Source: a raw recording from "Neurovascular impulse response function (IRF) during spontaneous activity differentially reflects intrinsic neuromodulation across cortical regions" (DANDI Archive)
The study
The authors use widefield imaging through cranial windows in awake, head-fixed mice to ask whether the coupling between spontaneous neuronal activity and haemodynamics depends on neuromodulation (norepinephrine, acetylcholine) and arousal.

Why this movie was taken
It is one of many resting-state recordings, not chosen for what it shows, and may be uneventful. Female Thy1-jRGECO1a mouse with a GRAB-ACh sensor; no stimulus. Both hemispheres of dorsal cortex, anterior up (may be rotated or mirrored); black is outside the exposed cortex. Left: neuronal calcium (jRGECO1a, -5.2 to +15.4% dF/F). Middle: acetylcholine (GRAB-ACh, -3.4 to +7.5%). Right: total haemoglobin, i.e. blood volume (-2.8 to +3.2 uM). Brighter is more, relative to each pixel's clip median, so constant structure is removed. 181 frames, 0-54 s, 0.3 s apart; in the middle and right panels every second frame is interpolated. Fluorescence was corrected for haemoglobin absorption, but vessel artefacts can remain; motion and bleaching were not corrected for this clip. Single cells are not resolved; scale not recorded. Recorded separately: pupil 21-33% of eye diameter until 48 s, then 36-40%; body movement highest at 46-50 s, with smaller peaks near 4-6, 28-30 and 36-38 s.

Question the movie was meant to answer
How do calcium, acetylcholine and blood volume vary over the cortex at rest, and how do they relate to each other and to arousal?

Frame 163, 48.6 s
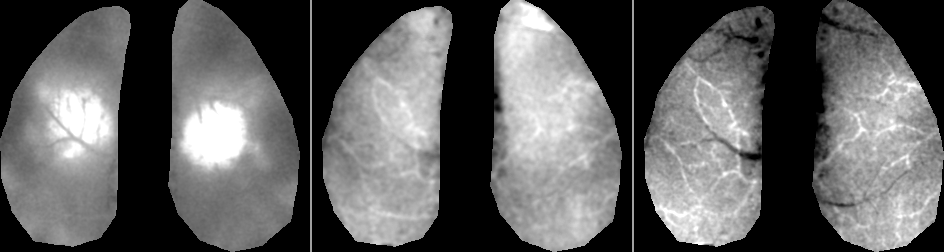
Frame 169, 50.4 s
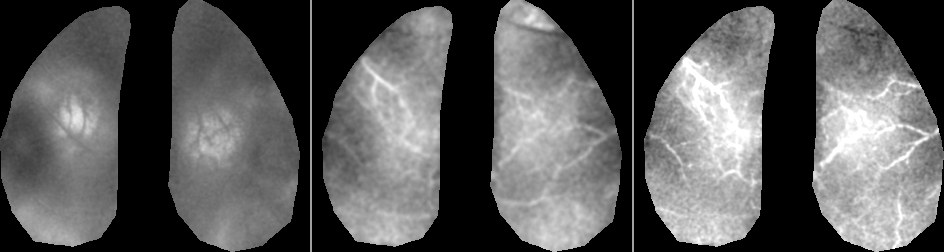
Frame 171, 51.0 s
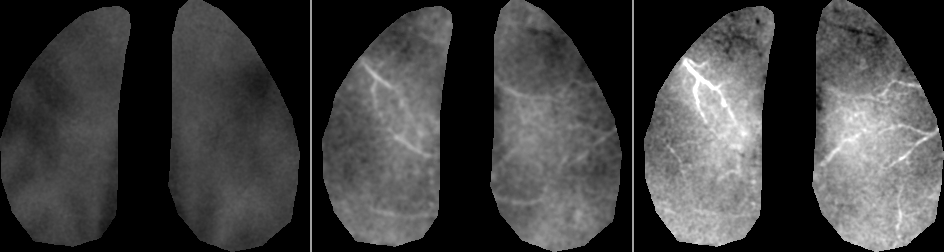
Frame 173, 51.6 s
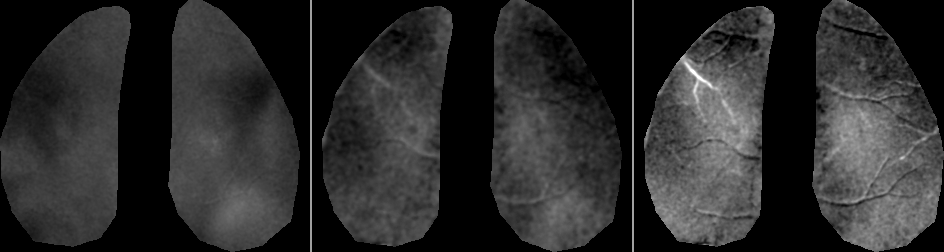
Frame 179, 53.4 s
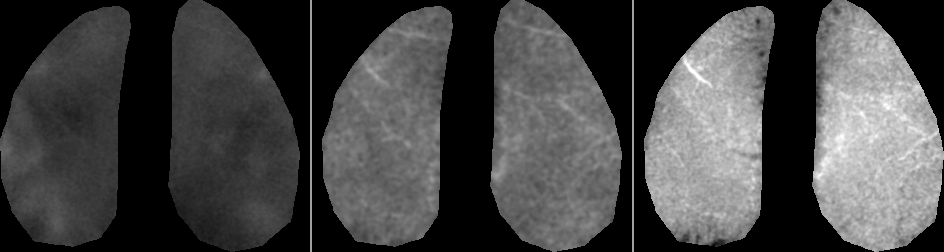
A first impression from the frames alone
A feeding vessel tree empties from its far branches back to its trunk, and the trunk stays full seconds after firing stops. Seen: the branches are full at 49.2-50.4 s. Central calcium is lost by 51.0 s. Fine distal twigs then fade, followed by the two main daughters (51.6 s) and the last side branch (52.2-53.4 s), while the trunk is still bright at 53.4 s and fainter at 54.0 s. No equally persistent trunk is obvious opposite. Inference: this is probably a surface artery, since it does not behave like the midline-draining vessels. The segments recover at different speeds, so one cortical haemodynamic kernel would mix fast distal and slow proximal components. Conducted dilation of upstream arteries is established; the ordered distal-to-proximal recovery over about 3 s after spontaneous firing is less familiar. A larger vessel may simply stay above the visible contrast longer.

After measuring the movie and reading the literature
Once, a feeding artery outlasted its branches
After one strong burst of activity and movement in an awake mouse, the branches of a surface brain vessel lost their extra blood within about two to three seconds while its trunk kept much of it, but the same vessel did the opposite after a smaller burst in another recording, so this is not a fixed rule.

The test against generality comes first. The same left vessel brightens in another recording of this mouse (744) with equal starting excess in trunk and daughter (0.56 and 0.57 uM). One real frame later the trunk is at 0.08 and the daughter at 0.37 (SD 0.13-0.14): trunk first, the reverse of the claim. Across nine further trees or vessel events in four other movies, none has a proximal-minus-distal difference whose confidence interval excludes zero. Trends in mouse 763 and 752 are mostly in the claimed direction but inconclusive. The fifth movie, 813, was only viewed.

Within this movie, the reader's sequence is real in one event. Central calcium collapses between 50.1 and 51.3 s. By 52.2 s the main daughter and distal side branch are close to baseline and the side branch holds 0.69 uM, while the trunk holds 1.57. At 54.0 s the trunk still holds 0.91 and the others none beyond noise. The trunk profile is one positive peak, not a motion edge. A path in the opposite hemisphere, R_B, also keeps more proximally (0.42 against 0.17), so the event is not purely one-sided; two other right paths trend the same way without excluding zero, and one low left path does not.

Could the processing have produced it? The order in f173-181 is not made by the display, since those frames are almost unclipped. But 60-90% of the trunk core is clipped at 50.4-51.0 s, so peak-normalised decay is unobtainable. Every second frame is an average of its neighbours, median subtraction sets zero per pixel, the clip ends before the trunk recovers, and this event is the largest in the excerpt. The order is a step near a branch point, not a smooth retreat: distance does not predict persistence on the main HbT path (rho -0.15).

Amplitude is the main rival. From about 1.1-1.3 uM the trunk falls 0.33 +- 0.16 uM/s against 0.70 +- 0.16 in the daughter and 0.42-0.58 +- 0.19 in the side branch, suggestive but within about 1.6 SD. From its fullest, the trunk fell fast (0.94 +- 0.27).

Seen: late trunk emptying once. Untested: artery identity, dilation, mechanism, and any single-kernel consequence. Retrograde dilation to upstream pial arteries in awake mice is known (PMC7481125), with variable onset timing between arbors (PMC8270975); what remains new is a single recovery order that does not repeat here. The record does not mention it and the full paper was not found. Interest is low.

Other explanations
1. Larger starting amplitude, or compressive optics and clipping in a thick vessel, with no segment-specific kinetics: 35%. For: the trunk begins fullest; GRAB fraction follows amplitude (rho 0.66); at equal small amplitude (744) the trunk is not late. Matched-amplitude test in this movie: trunk from 1.30 uM falls 0.33 +- 0.16 uM/s; daughter from 1.07 falls 0.70 +- 0.16; side branch from 1.18 or 1.06 falls 0.42 or 0.58 +- 0.19. The trunk looks slower but by only about 1.6 SD at most, so the test does not settle it; from 2.13 the trunk fell at 0.94 +- 0.27, not slow. Against: one shared exponential would give equal fractions.
2. Systemic arousal or pressure keeping the trunk open (pupil 40% at 48-52 s, record): 5% as a separate cause; not separable.
3. The trunk is a vein: 5%. Against: lateral entry, brightening with activity, unlike midline-draining vessels. HbO/HbR test not available.
4. Display threshold only, motion edge or local firing: together 5%; each has evidence against.

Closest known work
Nearest: PMC7481125 (passages opened): whisker stimulation in awake mice, dilation spreading retrogradely to upstream pial arteries, maximum 1.3-2 s after onset. Same: awake mice, pial arteries. Differs: evoked, onset rather than recovery; no segment decay times in the passages read. Left as new: only the single-event recovery order after spontaneous activity, not repeated here.
PMC8270975 (passages opened): onset timing differs between arbors; delayed pial arteriole in olfactory bulb. Differs: evoked onset, two-photon. Its variable timing across networks fits the inconsistency here.
PMC6286957 (passages opened): gap-junction block cuts pial (7.0 to 3.2%) but not penetrating artery dilation; anaesthetised rat, evoked.
PMC11931294 (passages opened): locomotion HbT in artery, vein and parenchyma of awake mice; one ROI per class, no successive segments.
PMC7693336 (passages opened): vessel size follows arousal; no segment order.
PMC7935492 (abstract only): retrograde capillary-to-arteriole signals.

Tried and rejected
Tests the claim needs. Run: equal fractions by segment (differ on L_main and R_B only); replication (0 of 5 movies, reversed in 744); matched amplitude (not decisive); motion edge (rejected); GRAB clipping (trunk practically unclipped). Cannot be run here: unclipped peak normalisation, native 10 Hz HbT (panel keeps every 6th frame), HbO/HbR identity, vessel diameter, recovery after 54.0 s.
Withdrawn from my first version: '2 of 5 movies repeat it'; the trends in 763 and 752 have CIs that include zero. The claim that 752 R mid lacks the pattern is also withdrawn: it is inconclusive (0.43, -0.08 to 1.31).
Rejected: smooth distance gradient in HbT (rho -0.15); ordered onset (inconclusive). First GRAB offset was about 2 px wrong and corrected before checks.
Fifteen paths were tested without multiple-comparison correction, and the tree and time windows were chosen by eye. The CIs cover frame noise only.

